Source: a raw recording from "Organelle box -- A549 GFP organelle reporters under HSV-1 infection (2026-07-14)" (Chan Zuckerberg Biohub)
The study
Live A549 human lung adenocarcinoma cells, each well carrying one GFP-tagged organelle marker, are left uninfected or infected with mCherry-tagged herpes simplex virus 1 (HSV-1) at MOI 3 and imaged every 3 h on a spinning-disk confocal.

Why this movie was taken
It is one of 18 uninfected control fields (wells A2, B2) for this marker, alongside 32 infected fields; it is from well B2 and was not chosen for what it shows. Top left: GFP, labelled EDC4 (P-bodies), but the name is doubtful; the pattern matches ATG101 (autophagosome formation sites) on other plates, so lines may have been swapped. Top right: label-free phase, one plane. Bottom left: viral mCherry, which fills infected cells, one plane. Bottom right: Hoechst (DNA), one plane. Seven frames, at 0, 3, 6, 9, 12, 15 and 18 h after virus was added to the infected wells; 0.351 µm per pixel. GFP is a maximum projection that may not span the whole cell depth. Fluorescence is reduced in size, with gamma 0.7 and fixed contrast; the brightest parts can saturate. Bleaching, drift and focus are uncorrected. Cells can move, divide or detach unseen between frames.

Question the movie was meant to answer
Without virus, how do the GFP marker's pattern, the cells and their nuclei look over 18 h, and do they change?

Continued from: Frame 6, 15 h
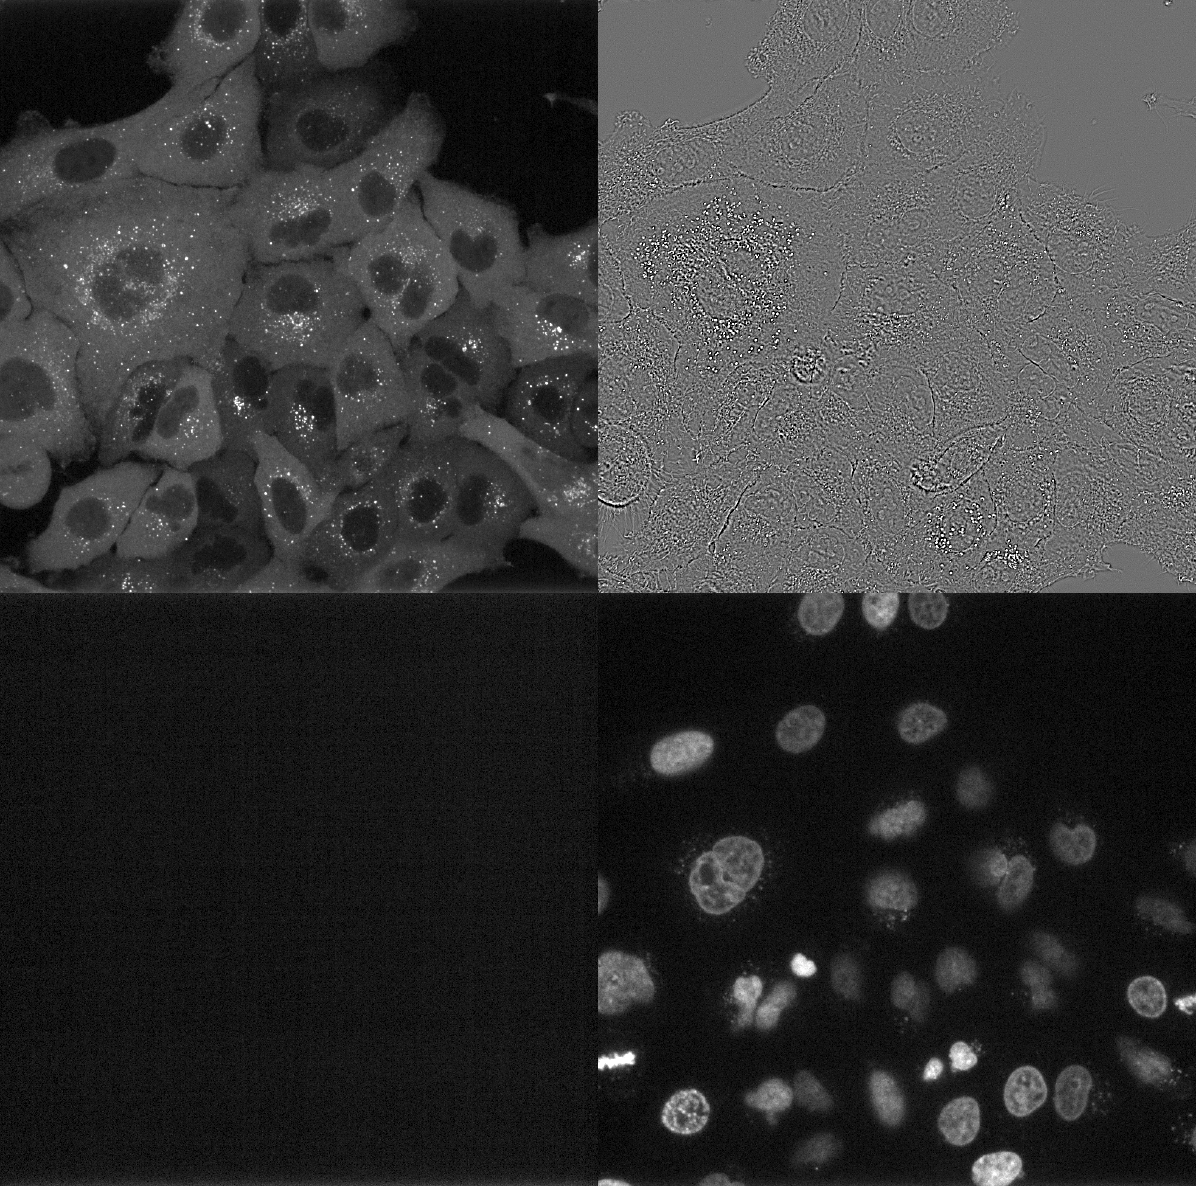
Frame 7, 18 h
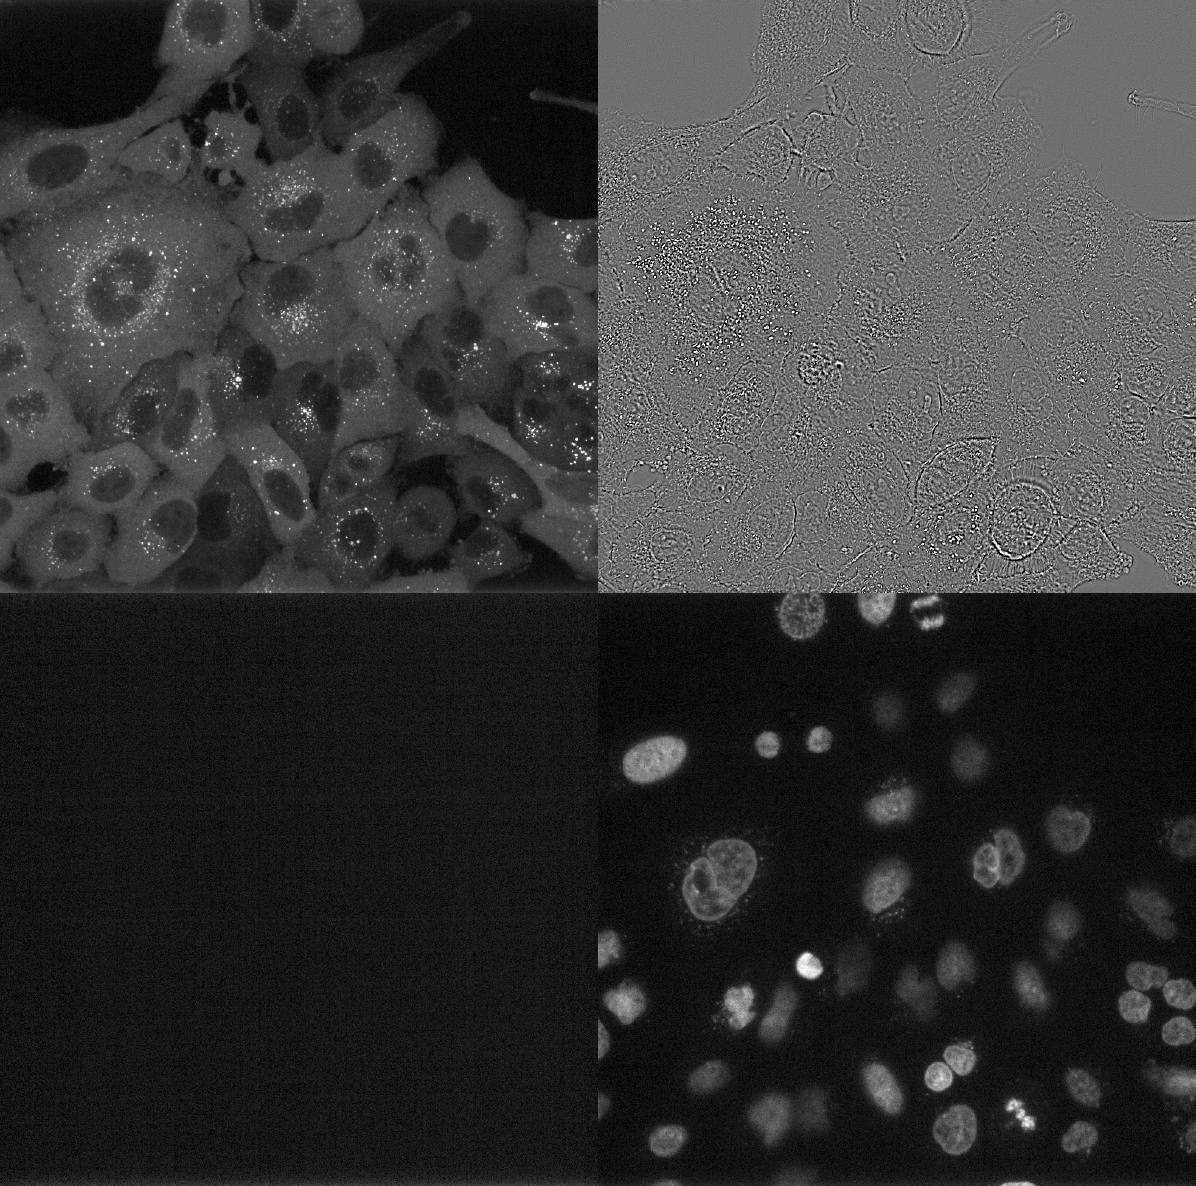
The uninfected population is dividing in a burst, with at least six new daughter pairs, in the upper island, left edge, lower left, lower right and (twice) right edge. One right-edge pair comes from the cell in mitosis at 15 h, and the lower-left pair from the cell with coarse chromatin, which supports prophase.

Two more cells are in mitosis. At the top, sister chromatids have separated into two parallel bars, so that cell is in anaphase; near the lower right, a rounded cell holds chromosomes clumped in a broken row, probably in late prometaphase. A neighbour of the anaphase cell has coarse chromatin and may enter next. Both mitotic cells show mostly diffuse GFP with small, faint puncta, about 1–2% of the local signal against a typical 4% around nuclei, while the new daughters, including all four at the right edge, carry brighter ones. The puncta therefore probably shrink or partly disperse in many mitoses and recover in early G1, but this is not universal, given the right-edge cell. P-bodies or autophagosome sites could both do this.

The two compact bodies of the lower island are now rounded, similar nuclei in a spindle-shaped body, which confirms division. The binucleate cell has not divided and keeps perinuclear puncta. With no viral mCherry over 18 h, the baseline is dominated by the cell cycle and migration.

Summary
These uninfected A549 cells crawl, join and divide, turning a loose island at 0 h into a more continuous epithelial sheet by 18 h, as cell cover rises from about 57 to 80% of the field. Edge cells carry ruffled margins from the start, and separate groups make contact at 9 h. One cell divides by 3 h, probably two by 6 h, three more by 12 h and two more by 15 h, when two others are in mitosis. By 18 h at least six new daughter pairs have formed, with two more cells in mitosis. Nuclei in view rise from roughly thirty to fifty, mainly through division but also as cells move in.

The GFP-tagged protein keeps a diffuse cytoplasmic pool and puncta, often perinuclear. The puncta are faint or few in three mitotic cells but bright in a fourth, and present in new daughters, so their loss in mitosis is partial and variable. One round Hoechst-bright body stays condensed throughout, probably a dead-cell remnant, while a compact GFP-bright cell survives and elongates.

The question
The movie answers it partly. Without virus, the GFP pattern is stable in kind: diffuse signal and puncta persist in interphase cells from 0 to 18 h, with large differences between neighbours. The number of bright puncta in the field stays near 1,200 while cells spread and multiply, so their density falls from about 48 to 35 per 1,000 µm². Another uninfected field in each well also shows a drop, so a modest decline is part of the baseline; spreading, sharing between daughters, bleaching or focus could cause it. The cells change more: they spread (0–9 h) and divide (3, 6, 12, 15 and 18 h). Interphase nuclei keep textured chromatin, and new daughters have smaller nuclei. mCherry stays at background, so rounding, bright chromatin and fainter puncta can arise without infection. The movie cannot identify the marker.

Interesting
1. Puncta are faint or few in the metaphase cell (15 h) and in the anaphase and prometaphase cells (18 h), but one right-edge mitotic cell (15 h) keeps them. Mitotic cells in two other uninfected fields likewise range from almost none to clear clusters. P-bodies, including EDC4, disperse in mitotic U2OS cells (PMC3534667), and autophagosome synthesis is reported repressed (PMC7138195) or promoted (PMC7282624), so this cannot name the marker. Mitotic stage, expression or projection depth could explain the variation. Full z-stacks every 5 min, after sequencing the tagged locus, with a CDK1 inhibitor, would test it.

2. The daughters seen at 6 h keep puncta and Hoechst specks mainly on opposite, outward-facing sides to 18 h. Centrosome and lysosome position could maintain this polarity. The pattern is clear but rests on one pair. Centrosome and lysosome markers, plus nocodazole, would test it.

3. The large binucleate cell never divides, while its neighbours do, and keeps dense phase granules around its nuclei. It could be arrested after failed cytokinesis, perhaps accumulating lipid or lysosomes. A smaller cell with two apposed nuclei also stays undivided from 6 to 18 h. Confidence is low, since 18 h may be shorter than their cycles. Longer imaging, p21 and EdU staining, and lipid and lysosome dyes would test it.

